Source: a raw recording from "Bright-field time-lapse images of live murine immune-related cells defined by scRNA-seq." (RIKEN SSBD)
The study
The depositors filmed single live mouse cells in bright field, then isolated each with an automated cell picker and profiled it by single-cell RNA sequencing, which assigned its type. One set covers three cell lines (T cell, leukemia, hematopoietic progenitor); another covers primary blood CD4+ T, CD8+ T and B cells.

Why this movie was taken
It is one of many recordings pairing a live cell's appearance with its sequencing-defined type. This cell was assigned to the leukemia line; the three lines were apparently imaged as a mixture (inferred from the file name). Greyscale transmitted light, Nikon Ti2-E, 20x objective, one focal plane; brightness is optical contrast and depends on focus, not a reporter. 30 frames, 1 min apart, 0 to 29 min. The field is a 32 x 32 µm crop, enlarged 4x to 0.08 µm per pixel, with fixed contrast. The crop appears to be re-centred on the cell, so travel across the dish cannot be read, and neighbours or debris may shift. Any other cell is of unknown type. No treatment or control is recorded; medium, temperature and substrate are unknown.

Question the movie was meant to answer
No specific question is recorded; what shape, texture and movement does this cell show over 29 min, and how, if at all, do they change?

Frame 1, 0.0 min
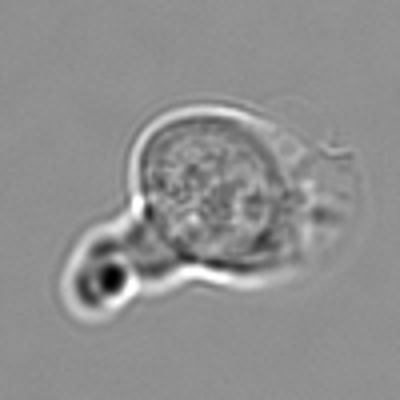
The subject is a single mouse leukemia cell, alive and unlabelled, later picked and typed by its RNA. In other motile blood cells, actin polymerisation pushes out a thin leading sheet, while myosin II contracts the cortex and gathers the rear into a stalk-like uropod. Between them the nucleus, usually the largest and stiffest part, fills most of the body. The recording asks how this cell's form and internal texture behave over half an hour; with no treatment, any change should be its own activity or a response to the dish.

The cell already looks polarised. Its rounded body, about 12 µm across, is packed with granular texture, probably nucleus plus organelles, though no nuclear boundary is certain. On one side the cell spreads a thin, faint sheet with folds or ridges, low in contrast as expected of a flat lamella. On the opposite side the body narrows at a sharp neck into a thick protrusion, shaped like a uropod, ending in a dense, strongly refractile sphere about 2 µm wide. That sphere could be a vacuole or lipid-rich inclusion, or debris or a cell fragment held at the rear. Migration is therefore plausible, but one frame cannot show direction, and re-centring will hide net travel.

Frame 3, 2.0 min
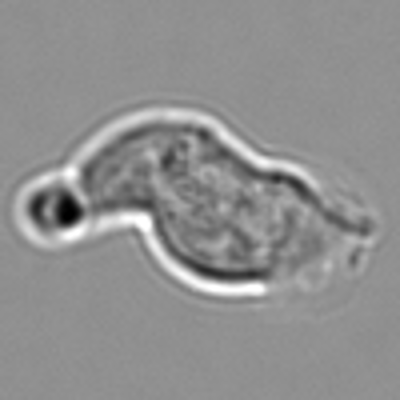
The cell is actively remodelling its cortex, changing from a rounded body with a tail into a long, bent form within about two minutes. In the first minute the front sheet draws into a smaller, ruffled lobe, while the sharp neck behind the body widens into a smooth taper. By the second minute the body has stretched and narrowed, and a new thin margin and a narrow process lie at its front, now turned to one side relative to the tail.

The rear is now a broad, smoother segment, set off from the granular body by a deep notch on one flank and an oblique internal boundary, possibly the back of the nucleus. Probably actin protrusion is renewing the front while uneven myosin contraction squeezes and bends the body, pushing its contents forward. Travel itself remains unmeasured.

The refractile sphere stays at the tail tip, beyond a tight constriction, so it is firmly attached, though possibly still external.

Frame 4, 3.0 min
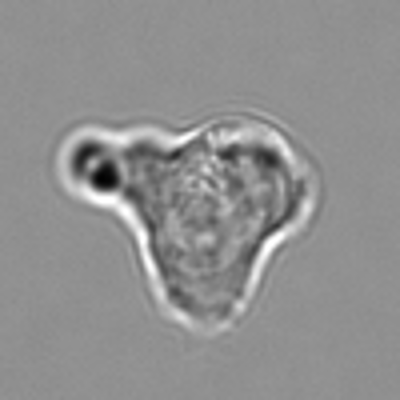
The cell has given up its elongated form, pulling in its rear while pushing out in two directions at once. From bulb to far edge it shortens from roughly 28 to 20 µm within a minute. The smooth rear segment contracts into a short stub, and the deep notch and oblique boundary beside it disappear, so that boundary was probably a transient fold or constriction rather than a lasting nuclear edge.

The old narrow front process is gone. The body now carries a rounded lobe with a thin margin opposite the tail, and a blunt lobe about 7 µm wide to one side, filled with granular cytoplasm. Myosin-driven rear contraction probably pushed contents forward while actin assembly supported two competing protrusions. A split need not mean a turn: in Dictyostelium, split protrusions mostly alternate from side to side and keep the path fairly straight, while new protrusions elsewhere on the cell tend to change it [PMC2668753]. Rolling or a changed attachment to the dish could contribute.

The tail bulb, about 4 µm across around a dense spot, remains attached and has moved closer to the body.

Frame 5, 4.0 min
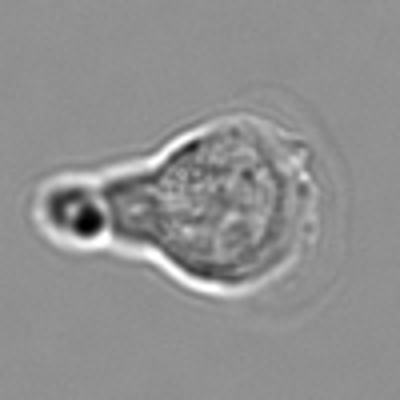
The cell has resolved its two protrusions into one and, for the moment, has a single front-rear axis again. The blunt side lobe is gone within a minute, its granular contents apparently drawn back into a rounded body about 13 µm across. The line from tail to body swings by about 25° as it goes. Opposite the tail, a narrow ruffled margin with small bright and dark points caps the body, and a very faint arc 2-3 µm beyond it is probably the edge of a flat lamella, although a diffraction fringe could contribute.

Probably actin assembly became concentrated at this front while cortical contraction recovered the losing lobe. In neutrophils, membrane tension raised by one front limits actin assembly elsewhere and so prevents second fronts [PMC4900667]; the same may apply here. The front now lies in line with the tail, so the split did not leave a lasting bend.

The rear has re-formed a smooth, symmetrical stalk about 5 µm wide, probably squeezed by myosin. The bulb keeps its size and inner arrangement through this reshaping, which suggests a compact, lasting body rather than a transient bleb.

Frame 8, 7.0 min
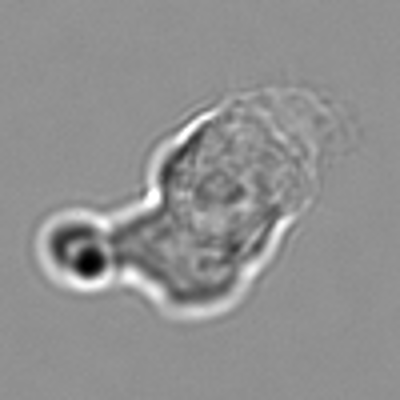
The cell keeps moving its leading edge from one side to the other. At 5 min several short, pointed ruffles project from one shoulder of the front. A minute later that shoulder is smooth, and a ruffled lobe about 6 µm wide stands at the opposite corner. By 7 min that lobe is gone, and a broad, thin, folded sheet spreads from the first side.

Probably actin assembly dies down at one site as it starts at another. The first two fronts leave the line from tail to body almost unchanged, but the third comes with a swing of nearly 20° toward it. One-minute sampling cannot separate new protrusions from a wave running along the edge.

The last switch bends the body about 45° from the stalk, with a sharp notch at the stalk on the inner side of the bend and creases along the opposite flank, as uneven cortical contraction could produce. The tail and bulb keep their form, so polarity looks stable at the rear but unsettled at the front.

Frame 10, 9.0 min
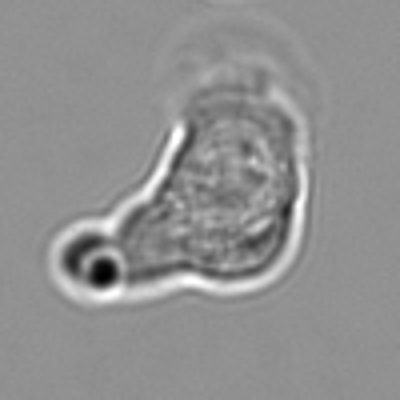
The cell is swinging its front further round in the direction of the 7 min bend, and the line from tail to body has now turned by nearly 30° since 6 min. The swing is not smooth. At 8 min the broad folded sheet has lost most of its contrast, leaving a very faint, streaked film that still reaches at least 6 µm beyond the body, while the body is a compact pear with the sharp stalk notch gone. By 9 min that film is gone and a new ruffled margin caps the body at a steep angle to the tail, with a faint arc up to 6 µm beyond it, either a thin lamella or partly a fringe.

The film at 8 min could be a sheet collapsing onto stuck retraction fibres, or one that has flattened. Probably cortical contraction recovered it before or while actin assembly restarted nearby, and cytoplasm followed the new front.

The rear changes too: the stalk shortens and widens, and one flank of the bulb now runs into the body without a notch. That favours the bulb lying within the cell's own membrane, though overlap could mimic this. Its dense spot and crescent persist.

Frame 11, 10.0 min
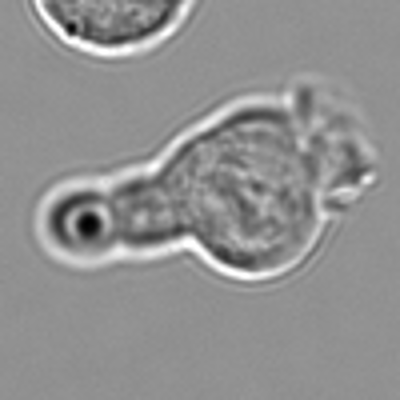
The cell has reversed its front's swing and straightened almost back onto the tail axis. The steep ruffled margin is gone, and the line from tail to body turns back by about 20°. A new folded lobe, about 6 µm long and 10 µm wide, stands nearly opposite the tail, with a bright, sharp fold at one corner that is probably sheet lifted out of focus.

Probably actin assembly shifted along the front while cortical contraction rebuilt the rear. The body rounds up and the stalk re-forms, about 5 µm wide with a sharp notch on one flank, stretching the cell from roughly 23 to 27 µm. Granules extend into the stalk, so it holds cytoplasm.

The bulb is again set off on both flanks, so the smooth flank at 9 min was temporary, and its dense spot is now more central.

The edge of a rounded neighbour comes into view beside the tail for the first time. Either cell may have moved, so this does not yet show migration.

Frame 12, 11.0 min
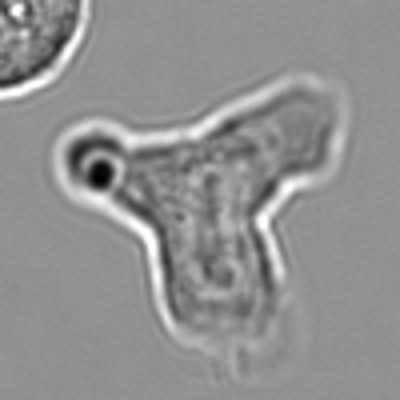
The cell has split its front again, more deeply than at 3 min. Within a minute the rounded body is gone and the cell is three-armed. One arm, about 7 µm wide, points roughly away from the tail with a smooth, blunt end. The other, about 8-9 µm wide, extends steeply to the side, filled with granular cytoplasm and tipped by a faint, creased lamella.

Actin assembly is probably now strongest at the side arm, since only it carries a thin, ruffled margin. The smooth arm is probably the former front: the neighbour has slid about 10 µm rearward relative to this cell, as a minute's travel along that arm would produce, though the neighbour may itself have moved. A sharp notch between the arms fits cortical contraction there. Because the broad body reshaped so quickly, the nucleus is probably quite deformable, although its boundary remains unseen.

The stalk shortens into a taper, and one bulb flank again runs into the body. Its dense spot lies off-centre but persists, still marking the rear.

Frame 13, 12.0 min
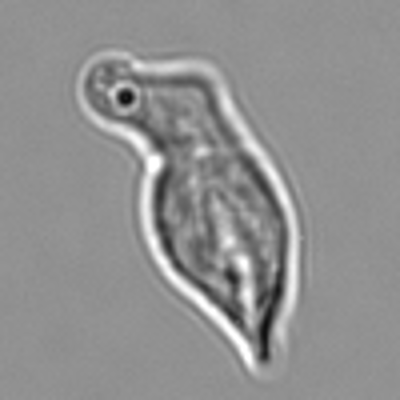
The cell has resolved its split in favour of the side arm, the one with the thin ruffled margin, which supports my reading that actin assembly was strongest there. Within a minute the smooth arm shrinks to a blunt corner beside the tail, the three-armed form becomes a spindle about 27 µm long, and the line from tail to body swings nearly 40° toward the winning arm. The losing arm's contents were probably squeezed into the body by cortical contraction.

The lamella on the winning arm is gone too. The front now tapers to a point, with high-contrast creases converging on it, probably a sheet gathered or folded as it withdraws, so this may be a collapsing front rather than an advancing one.

The neighbour has left the crop on the tail side, which would fit forward travel, though it may have moved itself.

The bulb now looks finely granular, its crescent has faded, and its dense spot looks only about 1 µm wide instead of 2, ringed by a crisp bright line. An inclusion is unlikely to shrink that fast, so the bulb has probably tilted or changed height relative to the focal plane. The view suggests cytoplasm around the inclusion.

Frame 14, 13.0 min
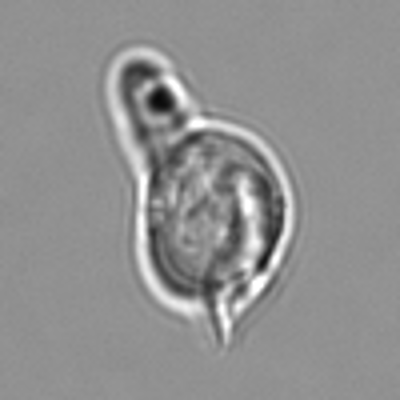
The cell is withdrawing the pointed front and rounding up, which supports my reading at 12 min that this front was collapsing. The spindle becomes a smooth body about 12 by 15 µm, and the blunt corner left by the losing arm is absorbed into it. Only a thin spike about 3 µm long remains at the former front, probably a gathered fold of membrane or a retraction fibre still stuck to the dish. Cortical contraction has probably outpaced actin assembly, since no lamella is visible.

A bright, curved ridge about 9 µm long now runs inside the outline from near the spike. It is probably a deep surface fold left as the sheet was drawn in, although a nuclear edge is possible.

The rear becomes a finger about 5 µm wide, and the separate bulb is lost within it. The dense spot again looks nearly 2 µm wide, as expected if its small size at 12 min was a focus effect. It sits about 1 µm farther from the tail's end, with cytoplasm extending beyond it, so the inclusion may shift a little inside the tail.

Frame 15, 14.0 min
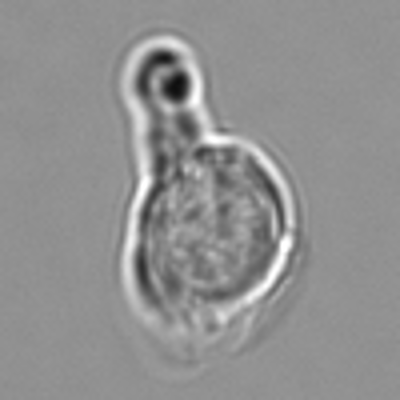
The cell has restarted its front, ending the rounded pause. The spike is gone, and a thin, creased sheet fans out from much of the same end of the body, reaching about 4-5 µm at its furthest, opposite the tail. Its faint outer arc may be partly a fringe. Actin assembly has probably resumed there, so collapse did not erase polarity at this end.

The long bright ridge has vanished within a minute, which favours a temporary surface fold over a nuclear edge. Behind the new sheet, a rounded granular region about 9-10 µm wide is bounded by a dark curve. It could be the nucleus, with organelle-poor lamella ahead of it, but cortical curvature could look similar.

The stalk lengthens and narrows to about 4-5 µm, its tip swelling slightly, probably through renewed rear contraction. The dense spot again lies well beyond the neck, beside one flank, with granular cytoplasm between. The stalk has probably drawn out behind it, so the inclusion's approach to the body was reversible.

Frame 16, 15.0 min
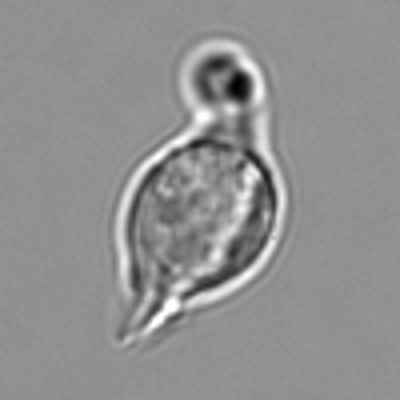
The cell has collapsed its renewed front within a minute, so the restart at 14 min did not last. The fanned sheet has gathered into a narrow, tapering process about 5 µm long with bright, lengthwise creases, swung toward one side of the front. The line from tail to body swings the same way by nearly 30°, carrying on the turn that began with the split. Probably actin assembly faded while contraction or membrane tension drew the sheet together, perhaps with its tip still stuck to the dish.

A bright inner ridge, now about 11 µm long, runs from near the process along one flank almost to the tail. As at 13 min, it accompanies front withdrawal, which favours a recurring surface fold. However, the smoother region beyond it keeps open a nuclear edge, which I leaned away from at 14 min.

The cell loses the outer sheet but keeps almost its full length, about 26 µm, because the process takes the sheet's place, while the stalk becomes a short, broad neck. The bulb is round again, notched on only one flank, and its dense spot stays beside the other flank, so rear identity outlasts another failed front.

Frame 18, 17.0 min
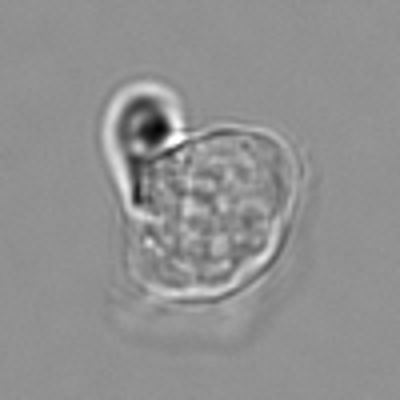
The cell has switched from withdrawing its edge to spreading, building its broadest thin margin of recent minutes. By 16 min the pointed process is gone and the front has widened, with a small bright knob on one flank, probably a raised fold or short protrusion. A minute later the body has bulged toward that flank, and a faint sheet reaching about 4 µm borders the front and continues more narrowly around that side. Actin assembly has probably spread along the edge. The spreading is in the sheet: the thicker body keeps about the same area. Its weaker halo suggests gentler edges or a change in height, while the bulb stays strongly refractile, so focus alone is an unlikely explanation.

The long inner ridge vanished by 16 min, again favouring a surface fold over a nuclear edge.

The tail first stretched into a symmetrical stalk, then shortened sharply, leaving the bulb against one corner, continuous with the body along one flank. In that last minute the line from tail to body swings back by about 40°, undoing part of the turn made since the split. The dense spot persists, so the rear marker survives this spreading.

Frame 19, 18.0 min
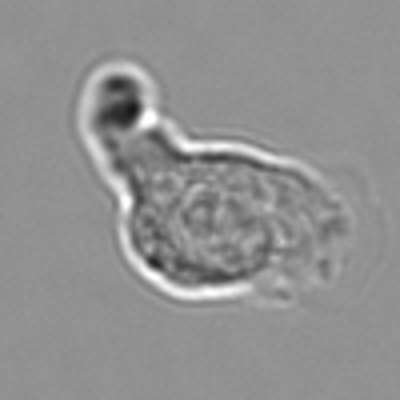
The cell has turned its brief spreading into a new, narrower front on the flank it was bulging toward at 17 min. Within a minute the broad sheet at the old front is gone, leaving a smooth edge with a strong halo. The new front has an irregular margin with small ruffles and almost no halo, as a thin edge would, and a faint arc 2-3 µm beyond is either lamella or fringe. Actin assembly has probably become concentrated here while cortical tension returned along both sides, rounding and thickening them.

The rear re-forms a smooth stalk about 5 µm wide, lengthening the cell to about 25 µm and probably reflecting renewed contraction. The body lies at an angle to the tail, so this is another reorientation rather than a proven turn.

Inside, curved boundaries partly enclose a rounded region about 7-8 µm wide, a plausible nucleus. The bulb now shows two dense areas, the larger nearer the neck, so its contents have probably rearranged, although focus could contribute.

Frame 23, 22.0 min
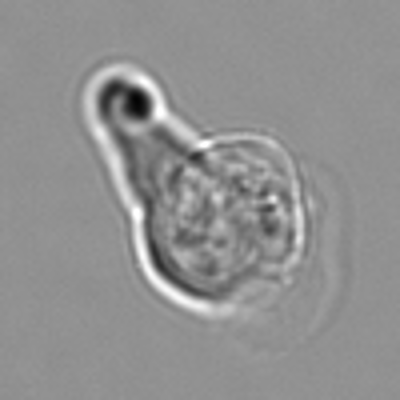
The cell now holds one front for several minutes, its steadiest polarity so far. The flank front of 18 min fades by 19 min, when ruffles reappear roughly opposite the tail. They stay around that end through 22 min, although they change shape. Actin assembly is probably still turning over locally, but no rival front takes over.

A faint arc 3-6 µm ahead recurs from 19 to 22 min. Because it spreads around the front and its distance from the body varies, a very thin lamella looks likelier than a simple fringe.

At 22 min one shoulder bulges smoothly behind a thin, bright rim, with granules reaching almost to it. This may be a pressure-driven lobe beside the actin-rich front, or local flattening.

The stalk lengthens into a taper, probably under rear contraction. In the bulb, one round dense spot about 2 µm wide and a crescent are distinct again by 20 min, so the two-part pattern at 18 min was temporary. The possible nuclear outline cannot be followed reliably.

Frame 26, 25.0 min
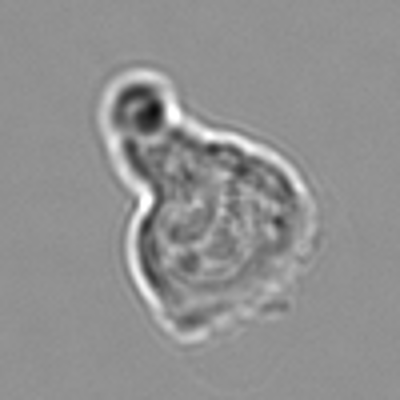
The cell moves its ruffles from corner to corner while its overall polarity holds: the line from tail to body turns by less than 10° between 22 and 25 min. At 23 min a small creased process projects from one corner of a wedge-shaped body. A minute later that corner is smooth and rounded, and a thin ruffled margin with a faint arc beyond it occupies the opposite corner. By 25 min that side too is smooth, and ruffles run broadly across the end opposite the tail. A faint arc lies somewhere ahead of the front half in every frame, so a thin lamella probably persists while ruffling moves along it. Probably actin assembly relocates along the edge while cortical tension restores each abandoned site. The shoulder bulge flattened by 23 min, so it was transient.

The rear shortens by 24 min, and granules now fill the neck almost to the bulb, where the stalk looked smoother at 22 min; a deep notch on one flank at 25 min suggests uneven contraction. The dense spot and crescent persist.

Curved boundaries again outline a rounded region about 7 µm wide, with a smoother zone ahead of it. This revives the possible nucleus of 18 min, though cortical folds remain possible.

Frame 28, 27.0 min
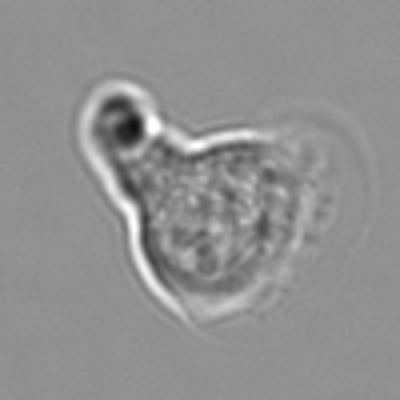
The cell pauses its ruffling, then builds a broad front on one flank, turning the front away from the tail axis again. At 26 min the ruffles of 25 min have mostly smoothed into a rounded edge, with faint arcs beyond two separate stretches of it, perhaps two very thin competing lamellae. By 27 min the flank side is ahead: its halo is largely gone, ruffles dot the margin, and an arc lies up to 5-6 µm beyond the body. Actin assembly is probably now strongest there, though a fainter edge still borders the other side. That side's corner narrows to a point, probably a gathered or withdrawing edge.

The neck changes with the front. Its deep notch sharpens at 26 min and then opens, while a notch forms on the opposite flank, the inner side of the new bend, as shifting cortical contraction could produce.

The curved inner boundaries persist at 26 min but largely dissolve into granules by 27 min, so the nucleus remains uncertain. The bulb's dense spot and crescent persist.

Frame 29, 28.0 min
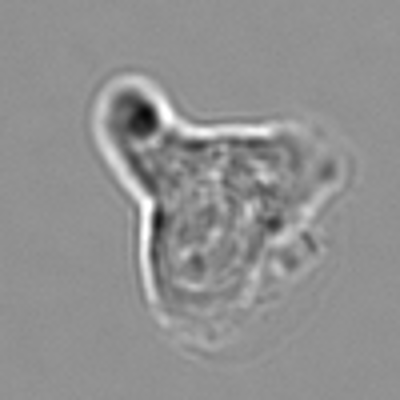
The cell has split its front again. Within a minute the body becomes two-lobed. One lobe, about 9 µm wide, extends from near the former pointed corner, now replaced by a ruffled margin. The other tapers toward the flank, where the wide faint arc has drawn in to a bright-edged tip.

Actin assembly has probably resumed at the first lobe and weakened along the flank. The cleft between them fits local cortical contraction, but creased folds lie in it and a faint arc spans its mouth, so a thin lamella may still bridge the lobes.

Curved boundaries reappear around a rounded region about 7 µm wide within the broader lobe. If this is the nucleus, it has followed that front, though folds remain possible.

The notch on the inner flank of the neck smooths out, while the opposite flank bends sharply. The bulb's dense spot persists, but its crescent is fainter, perhaps because of focus.

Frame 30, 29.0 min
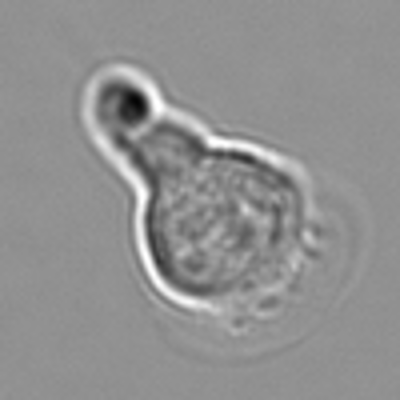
The cell ends the recording by merging its split front into a single one opposite the tail. Within a minute both lobes and the cleft disappear into a rounded body about 13 µm across. Small ruffles now sit where the cleft was, and a faint arc runs 3-5 µm beyond them. Since an arc already spanned the cleft at 28 min, a thin lamella probably bridged the lobes and cytoplasm filled in behind it. Cortical tension has probably rounded the abandoned corners, now smooth and strongly haloed.

The rear draws out into a smoother stalk about 5 µm wide, with a new notch where it meets the body on one flank, as renewed contraction could produce. The rounded inner outline of 28 min is no longer clear, so the nucleus remains unidentified.

Over 29 min the front keeps forming, splitting and collapsing within minutes, while the tail and its dense spot persist: a stable rear with a searching front. The line from tail to body, however, swung through about 140° in the first 15 min and has stayed within about 15° since 18 min. So the overall axis has become steadier even though each front is brief. Net migration remains unproven.

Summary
This leukemia cell behaves as a polarised amoeboid cell with a restless front and a lasting rear. Actin assembly probably builds its thin, ruffled margins, while cortical contraction probably recovers abandoned ones and shapes the uropod-like tail; neither was labelled. From 0 to 10 min the front forms, splits (3 min), swings (7-9 min) and straightens. At 11 min it splits deeply. The side arm wins at 12 min, then withdraws, leaving a rounded body with a spike at 13 min. Restart, collapse and broad spreading follow (14-17 min), then a steadier front opposite the tail (19-22 min). Renewed shifting and another split (28 min) end in a single front at 29 min.

The whole cell also reorients. The line from tail to body wanders over more than 50° in the first 10 min, turns by about 100° between 9 and 13 min as the split resolves, overshoots to about 140° by 15 min, and swings back by nearly 50° by 17 min. From 18 min it stays within about 15°, although ruffles still move from corner to corner. Passive rotation could contribute.

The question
Partly answered. The cell alternates between rounded, pear-shaped, spindle and multi-lobed forms, often within a minute (0, 2, 11-13, 28-29 min). Its body stays granular, with passing ridges or folds (13, 15 min), while the tail stalk shortens, lengthens and bends. The refractile inclusion persists at the rear. Ruffles and faint arcs mark changing fronts (9, 22, 29 min). I see no lasting trend toward spreading or rounding; the one lasting change is the steadier axis after 18 min. Re-centring hides speed and net migration: a neighbour slid about 10 µm rearward from 10 to 11 min, as forward travel would produce, but it may have moved itself. One focal plane leaves the nucleus and lamella extent uncertain. Three other leukemia cells in the dataset show no lasting bulb-tipped tail; one hardly changes shape and two make short-lived protrusions and folds. This cell should therefore not be taken as typical.

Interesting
1. A dense inclusion about 2 µm wide stays in the tail, always about 3.5-5 µm from its outer edge. It looks only 1 µm wide at 12 min, probably through focus. It could be a lipid droplet, vacuole or engulfed debris; endo-lysosomes gather in the uropod of other migrating leukocytes and support myosin activity there [PMC8184920, PMC13503823], so a large lysosomal body is another candidate. I am confident it persists, moderately confident it is internal, and unsure what it is. Membrane, neutral-lipid and lysosome dyes with confocal stacks would test this.

2. The axis turns about 100° as the front splits and one arm wins (9-13 min), overshoots, then settles by 18 min. Front competition may steer the cell. However, the 3 and 28 min splits ended with the front back in line with the tail, so splitting alone does not predict a large turn. I am fairly sure of the rotation, but not of its cause. Uncropped tracking with an actin reporter and faster imaging, with or without Arp2/3 inhibition, could separate active turning from flow or rolling.

3. Bright inner ridges appear as fronts withdraw (13, 15 min) and vanish within about a minute. They may be membrane folds that store surface for the next protrusion. Another leukemia cell in the dataset shows similar passing ridges leading into pointed tips. My confidence is moderate to low, because a nuclear edge remains possible. Membrane and DNA dyes imaged in three dimensions would distinguish these.

